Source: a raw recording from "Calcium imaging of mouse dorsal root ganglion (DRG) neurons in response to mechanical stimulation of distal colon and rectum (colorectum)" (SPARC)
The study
The authors image whole mouse dorsal root ganglia (DRG), ex vivo and still connected to the colorectum, to characterise how colorectal sensory neurons respond to mechanical and chemical stimuli and where they lie in the ganglia.

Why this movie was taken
It is one of many recordings, collected to survey ganglia from T12 to S1, and was not selected for what it shows. It films the L6 DRG of mouse 20200624 (female, 18.2 weeks, saline group). The stimulus, read from the file name, is mucosal shear: fluid flow along the colorectal lining (20-30 ml/min in the record). Onset times are not recorded. VGLUT2 sensory neurons express GCaMP6f (brighter when calcium rises); only a small share of a ganglion's neurons serve the colon. Top panel: widefield fluorescence, reduced in size. Bottom panel: same field, aligned, showing each spot's rise over its baseline relative to its surroundings (black none, white 4%), lightly smoothed; it hides field-wide changes, and focus shifts, movement or debris can light it up; rings or crescents during shifts are probably dust. 175 frames, 0 to 34.8 s, one in 12 of 2100 kept, so brief events can be missed. The record's frame rate and pixel size do not fit this file; scale unknown.

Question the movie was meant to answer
Do any neurons in this ganglion change calcium during the shear recording, and if so which and when?

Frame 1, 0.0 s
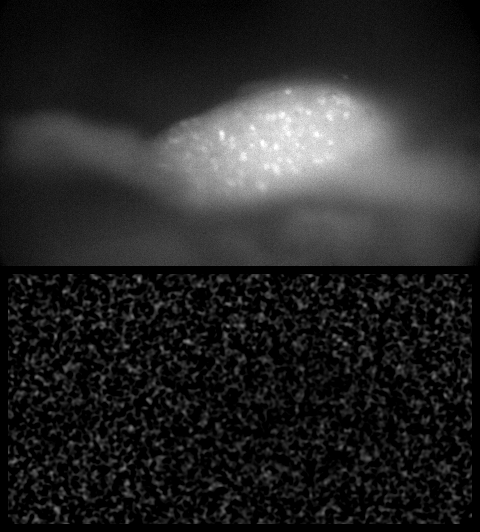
The L6 ganglion is a swelling packed with sensory cell bodies, continuous at both ends with paler tracts that are probably the dorsal root and the spinal nerve, though the frame does not show which is which. Each neuron has one axon that splits, one branch running to the periphery and the other to the spinal cord. In mice, L6 supplies the colorectum largely through the pelvic nerve. Flow along the lining should deform mucosal endings and open mechanically gated channels; if the endings reach threshold, spikes travel up the axon. Spikes that invade the soma open voltage-gated calcium channels, and GCaMP6f brightens within a fraction of a second, then fades more slowly as calcium is cleared. The experiment therefore reads colon signalling at the cell body, where only a few neurons are expected to answer.

At this moment no neuron stands out as active. Dozens of somata glow above the haze of deeper, out-of-focus tissue, but that steady brightness may reflect sensor expression, resting calcium or depth as much as activity. The change map shows only fine speckle, as dense outside the ganglion as within it, so it is noise. The ganglion appears to be at baseline; whether flow has begun is unknown.

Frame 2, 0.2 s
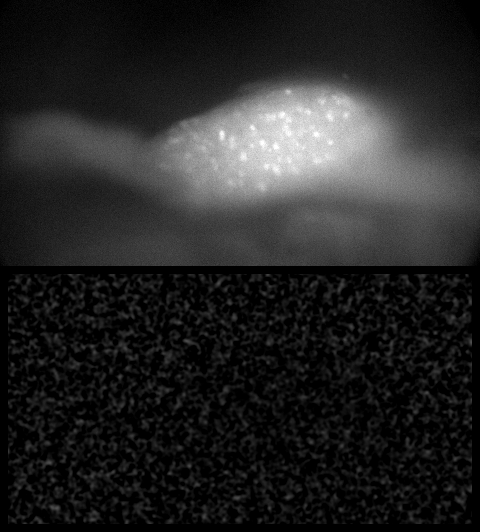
The ganglion's neurons stay at baseline over this fifth of a second. The same somata glow in the same places, and none rises above its surroundings in the change map. The speckle has faded, but it did so beyond the ganglion as well as inside it, so this is image noise rather than neurons falling quiet together. One faint curved streak lies outside the ganglion, where there are no sensory cell bodies, and is probably dust.

GCaMP6f can report spikes within such an interval. In a closely related colon-DRG preparation a single spike usually lifted the soma's signal by more than 3% within 200 ms (PMC6513768), so a volley reaching these in-focus somata should have begun to show, and even one or two spikes might. In a deep cell blurred by scattered light they could still be lost. The quiet therefore argues against widespread discharge at this moment, but it cannot tell whether flow has not started or has not yet driven the colon's endings to threshold.

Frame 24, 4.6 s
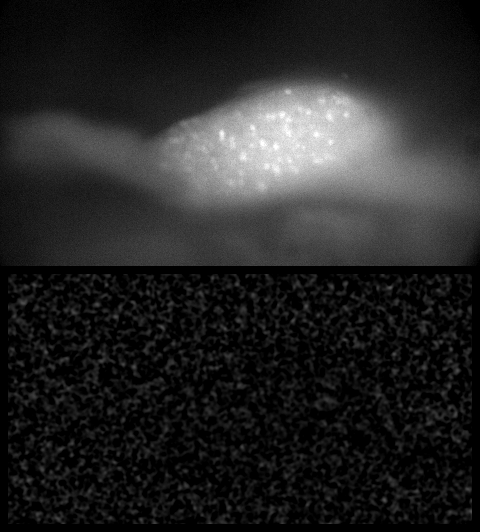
The L6 neurons remain at baseline through these four and a half seconds, but the colon may just have been disturbed. Between 4.4 and 4.6 s the whole ganglion shifts by a few hundredths of a soma's width and stays displaced. Somata at both ends move together, so this is tissue being tugged or pushed, not a calcium event. In two other shear recordings of this ganglion a similar shift comes at the same time, and several neurons brighten within about a second of it. Flow probably begins here and is felt along the attached nerve.

Before the shift, the same somata keep their brightness and none develops a rise that lasts. A faint patch near 3.8 s by the paler tract, away from the visible cell bodies, is gone by 4.6 s and is probably noise. Another very faint patch now lies among the somata; only persistence would make it a candidate. GCaMP6f in these somata usually takes 1-2 s to return to baseline (PMC6513768), so earlier firing should have left a trace. The quiet up to now is probably the pre-flow rest of this ganglion.

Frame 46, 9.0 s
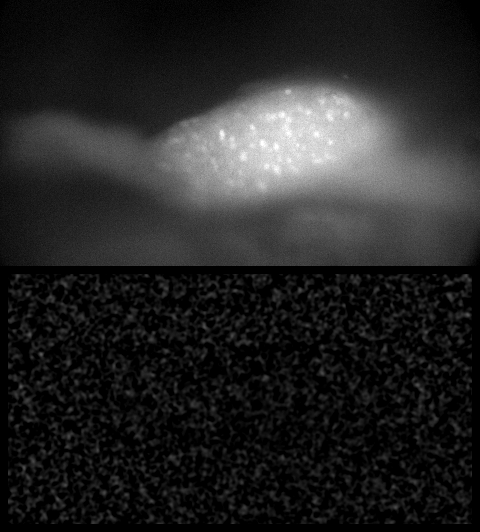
The L6 neurons stay at baseline through 9.0 s, although flow has probably been running since the ganglion shifted at 4.6 s. No soma shows a rise that persists. The faint patch among the somata at 4.6 s did not last, so it was probably noise. A brief bright point near 6.8 s lies at about the position of a small particle just beyond the ganglion's edge, so it is probably not a neuron.

The speckle is weaker over the ganglion than around it, which refines the first note: brighter tissue gives proportionally less photon noise. A sustained rise of a few percent in an in-focus soma should therefore show. In companion shear recordings at other focal depths of this ganglion, several neurons did rise soon after the same shift, so the stimulus can reach L6. Here the colon's input to the cells in focus is either absent or too weak to detect, which suggests that few shear-driven neurons lie in this layer. Haze from deeper cells still dilutes each neuron's own change, so sparse firing could be missed.

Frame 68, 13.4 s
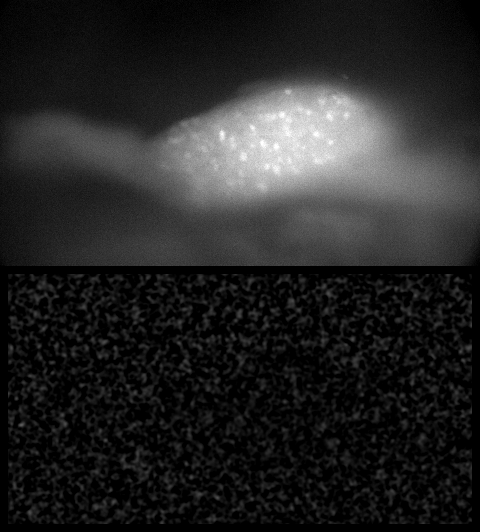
The L6 neurons remain at baseline through 13.4 s: the same somata keep their brightness and none shows a lasting rise. A faint streak at 12.0 s follows the ganglion's margin near one of the paler tracts and is gone by 12.6 s. It has the shape of an edge rather than a cell body, so it is probably noise or a slight tissue movement.

Conduction delay cannot explain this silence. Mouse colorectal afferents conduct in the C-fibre range (PMC6288476), and at roughly half a metre per second they would cover a few centimetres of nerve in about a tenth of a second, far less than the nearly nine seconds since the probable start of flow. Nor would the ganglion generate activity by itself, because DRG somata lack the synaptic network for it, and mucosal afferents of the colon are generally silent at rest (PMC6288476). During this interval the ganglion drifts slowly back from its displaced position without any step, as if the preparation were settling under steady conditions. The flat baseline therefore fits visible cells that are not being driven by the flow.

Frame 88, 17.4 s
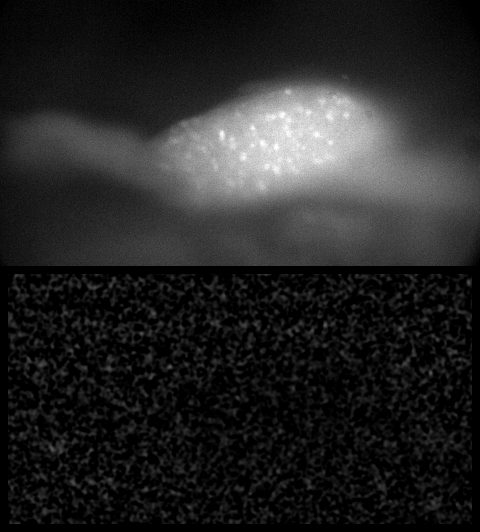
The L6 neurons stay at baseline through 17.4 s, now half the recording, with no soma brightening above its neighbours. The only distinct rise, a bright point at 15.4 s, sits on the small particle just outside the ganglion's edge and is gone by 16.0 s. The same particle probably lit up at 6.8 s, and its recurrence supports the earlier reading that it is debris shifting slightly, not a neuron firing.

If flow has been running since about 4.6 s, as seems likely, the way afferents adapt shapes what this silence means. In other work, mucosal afferents of the colon answer light stroking with a brief burst (PMC6288476), so they may fire mainly when flow starts, stops or changes, while others may keep firing through it. Sustained firing in an in-focus cell should have built up enough calcium to show. A short burst at flow onset should also have been caught, because the signal fades over 1-2 s and is sampled several times a second. The silence therefore argues against both in the cells in focus, but not in cells too deep to resolve.

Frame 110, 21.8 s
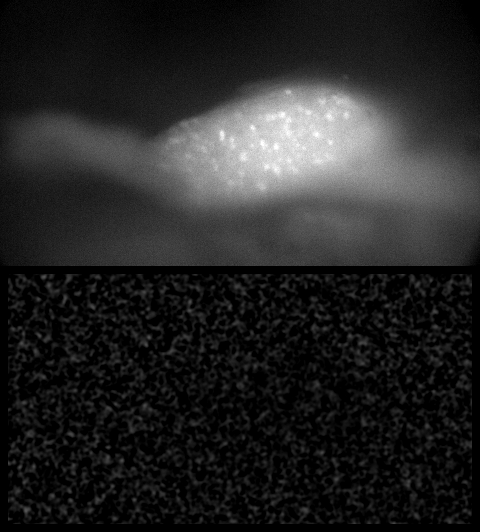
The L6 neurons stay at baseline through 21.8 s: the same somata hold their brightness and none shows a lasting rise. Faint points at 19.6 s and perhaps 21.0 s fall on the small particle beyond the ganglion's edge, as at 6.8 and 15.4 s, so they are most likely debris again. The flicker elsewhere is no stronger over the somata than over tissue-free background.

A quiet soma is not quite proof of a quiet axon. Each cell body sits on a side stem off its axon, and spikes can fail at that branch, although conduction there is generally reliable below about 5-10 Hz (PMC4686302). In principle a spike could pass toward the spinal cord without fully invading the soma. That could hide some spikes, but it is unlikely to hide firing in many cells at the low rates typical of colon afferents. The simpler reading is that few or none of the visible neurons are being driven by a flow that is probably running, because shear-sensitive colon neurons are rare, deep or absent in this layer.

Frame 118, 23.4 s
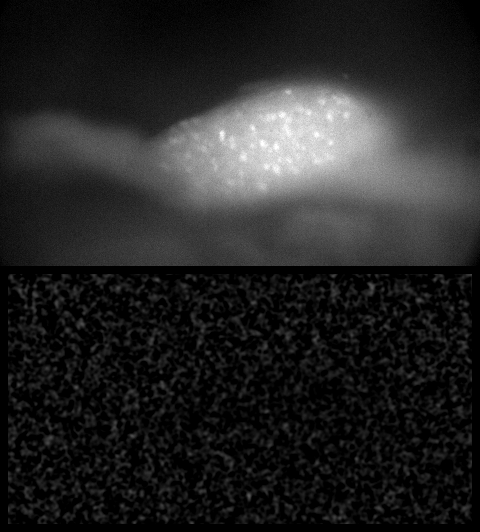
The L6 neurons stay at baseline from 21.8 to 23.4 s. The same somata glow above the haze, and none develops a rise that persists. The strongest flicker falls over the paler tract and the tissue-free background and changes from moment to moment, so it is noise and not spikes passing along the nerve.

Which cells could answer also matters. Colon neurons make up less than a tenth of L6 (PMC6513768); most others serve skin, muscle and other pelvic organs, and the dissection has probably cut their peripheral branches. Their silence says little about shear. The resting glow cannot identify the few still wired to the colorectum, but a companion recording can: in the same focal plane of this ganglion, during what is probably graded distension, at least one soma brightens and fades in step with the pressure changes. The corresponding site stays flat here. This view therefore does contain a neuron wired to the colon, and it behaves like a stretch-sensitive muscular afferent that ignores flow. In related work about half of L6 colorectal afferents were of that kind (PMC6513768).

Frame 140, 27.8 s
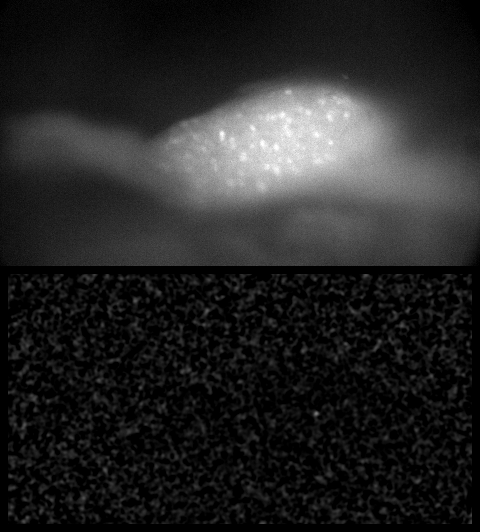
A single L6 neuron begins to raise its calcium at about 26.5 s, just as the whole ganglion makes a second small shift. The tissue moves between 26.4 and 26.6 s, opposite to its shift at 4.6 s, and stays there. Two other shear recordings of this ganglion show the same reversal at nearly the same time, so this is probably when flow stops and the colon relaxes. A compact, soma-sized point appears in the change map well inside the ganglion at 26.4-26.8 s, sags by 27.0 s, and is up again at the same spot from 27.4 to 27.8 s. The other visible cells stay at baseline.

The neuron's first pulse, 2-3%, is close to the rise of just over 3% usual for one spike in a related preparation (PMC6513768), so it may be only one or two spikes, followed by more. No soma stood out there at rest, so the cell is probably one with low resting calcium or little sensor. The coincidence suggests a mechanical trigger, such as an ending that answers the end of flow or the movement itself. The frames kept cannot tell which came first, and spontaneous firing remains possible.

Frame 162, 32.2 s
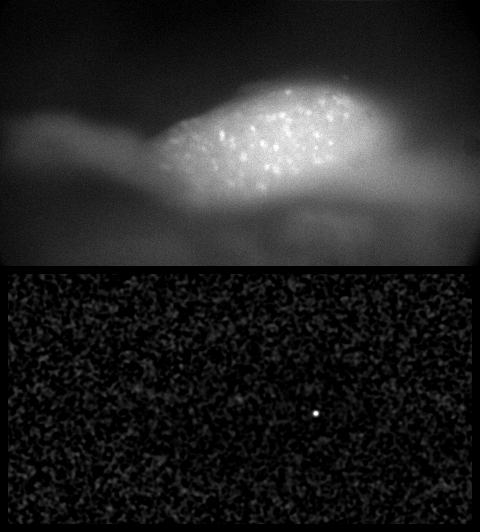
One L6 neuron is now in a sustained calcium rise. From about 3% above its surroundings at 27.8 s it climbs to 7-8% by 29.2 s and holds 8-9% through 32.2 s, exactly in place. A small soma that could not be told from the haze at rest is now visible there in the raw fluorescence. The ganglion's shift cannot have produced this: the tissue moved in one step, whereas the cell kept brightening for more than two seconds afterwards. A noise peak is untenable and a drifting speck unlikely, although a particle settling on the tissue could look similar.

The slow, uneven climb suggests calcium building up across repeated spikes. In related DRG somata GCaMP6f returns to baseline within 1-2 s, and transients begin to summate above about 0.5 spikes per second (PMC6513768). A plateau of some three seconds therefore probably means continued firing, though slow calcium clearance could prolong it. The change map tops out at 4%, but the raw signal shows no decline yet.

Neighbouring somata stay at baseline, so the activation is cell-specific. This suits one afferent excited by the end of flow or the movement, but spontaneous firing could look the same.

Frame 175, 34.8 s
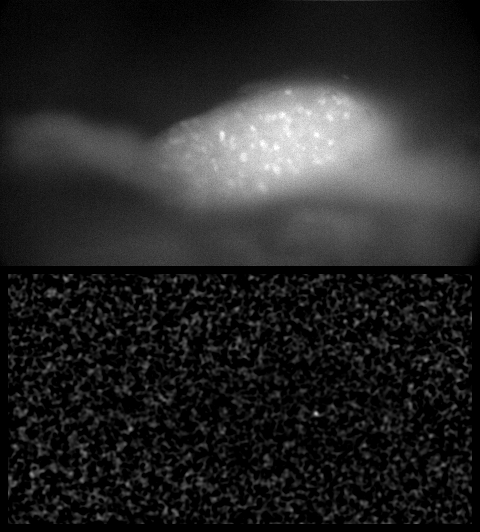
The active L6 neuron is returning toward baseline, so it has probably slowed or stopped firing while pumps and internal stores clear its calcium. Its signal holds near its peak until about 33 s, then drops to about half, 4-5% above its surroundings, by 34.0-34.8 s. The soma is dimmer in the raw fluorescence but still above its resting level, so the recording ends before recovery. This rise and fade at one fixed spot favour a calcium transient and weaken the settled-particle idea. Half the signal goes in about a second, faster than the climb of more than two seconds, as expected if the climb was spike-by-spike accumulation and the fall is clearance. The levelling near half could mean that some firing continues.

No other visible soma responds. A faint patch flickers over the paler tract but barely exceeds noise, and the stronger speckle at the end extends beyond the ganglion, so it is not neuronal.

The answer is one probable responder, active from about 26.5 s to the end, more than eight seconds. It began with the ganglion's second shift, probably the end of flow, and not with the first. With one event, a response to that change is plausible but chance is not excluded.

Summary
Each L6 sensory neuron can carry signals from its target organ to the spinal cord. Spikes that invade its soma open calcium channels, and GCaMP6f brightens. Shear should reach this ganglion only through the few neurons whose endings remain attached to the colorectum.

The whole ganglion shifts slightly twice, at 4.6 s and, in the opposite direction, at 26.6 s. Two other shear recordings of this ganglion show the same pair of shifts at nearly the same times, and in them several neurons brighten soon after the first. The pair probably marks the start and end of flow.

From 0 to 26.2 s, including most of that window, no visible soma showed a lasting rise. Repeated brief points, strongest at 15.4 s, fell on a particle outside the ganglion and were probably debris.

At 26.4-26.6 s one soma, indistinguishable from the haze at rest, began to rise. It sagged at 27.0 s, rose again from 27.4 s, reached 8-9% above its surroundings, held that until about 33 s, and had lost about half by the end. The other visible cells stayed at baseline. All times depend on an uncertain frame rate.

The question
The movie answers this partly. One neuron very probably changed calcium: a small, dim-at-rest soma well inside the ganglion, between brighter cells, from about 26.5 s until the recording ended at 34.8 s. Fixed position, soma-like size, gradual rise and fall, and a matching change in the raw fluorescence support a neuron over noise, debris or the tissue shift, which was a single step.

No neuron in focus visibly responded while flow was probably running. The responder started within a kept frame or two of the second shift, so it may answer the end of flow or the accompanying movement. The movie does not prove this: flow timing is inferred, the event occurred once, and this ganglion is not always silent, since a companion recording shows a cell already active before the first shift. Weak or deep responses, and a response shared across the ganglion, could have been missed.

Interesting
1. The responder began with the probable end of flow, not its start. Colon mucosal afferents fire brief bursts to light stroking (PMC6288476), so an ending that detects change could answer offset. Its several-second plateau, well beyond the 1-2 s recovery usual in these somata (PMC6513768), suggests repeated firing. Confidence is moderate in the coincidence, low in the cause. Repeated flow steps with a recorded pressure trace, at full frame rate, would test it.

2. A site in this focal plane that brightens in step with probable distension in a companion recording stays flat here. That fits a muscular afferent, tuned to stretch and not to flow; such classes made up about half of L6 colorectal afferents in related work (PMC6513768). Conversely, the shear movie's responder showed no clear rise during that distension, as a mucosal afferent would. Confidence is moderate because cells were matched by position only. Interleaving both stimuli without refocusing would test it.

3. The responder was invisible at rest while brighter somata stayed quiet, and no neighbour joined it. Low resting calcium or little sensor could hide a cell, so choosing cells by resting glow could miss responders; depolarising all cells with potassium would test this. The lack of spread fits other work in which dye coupling of DRG neurons to glia was absent in three-month-old mice and appeared with age (PMC9916822), but one event is weak evidence.

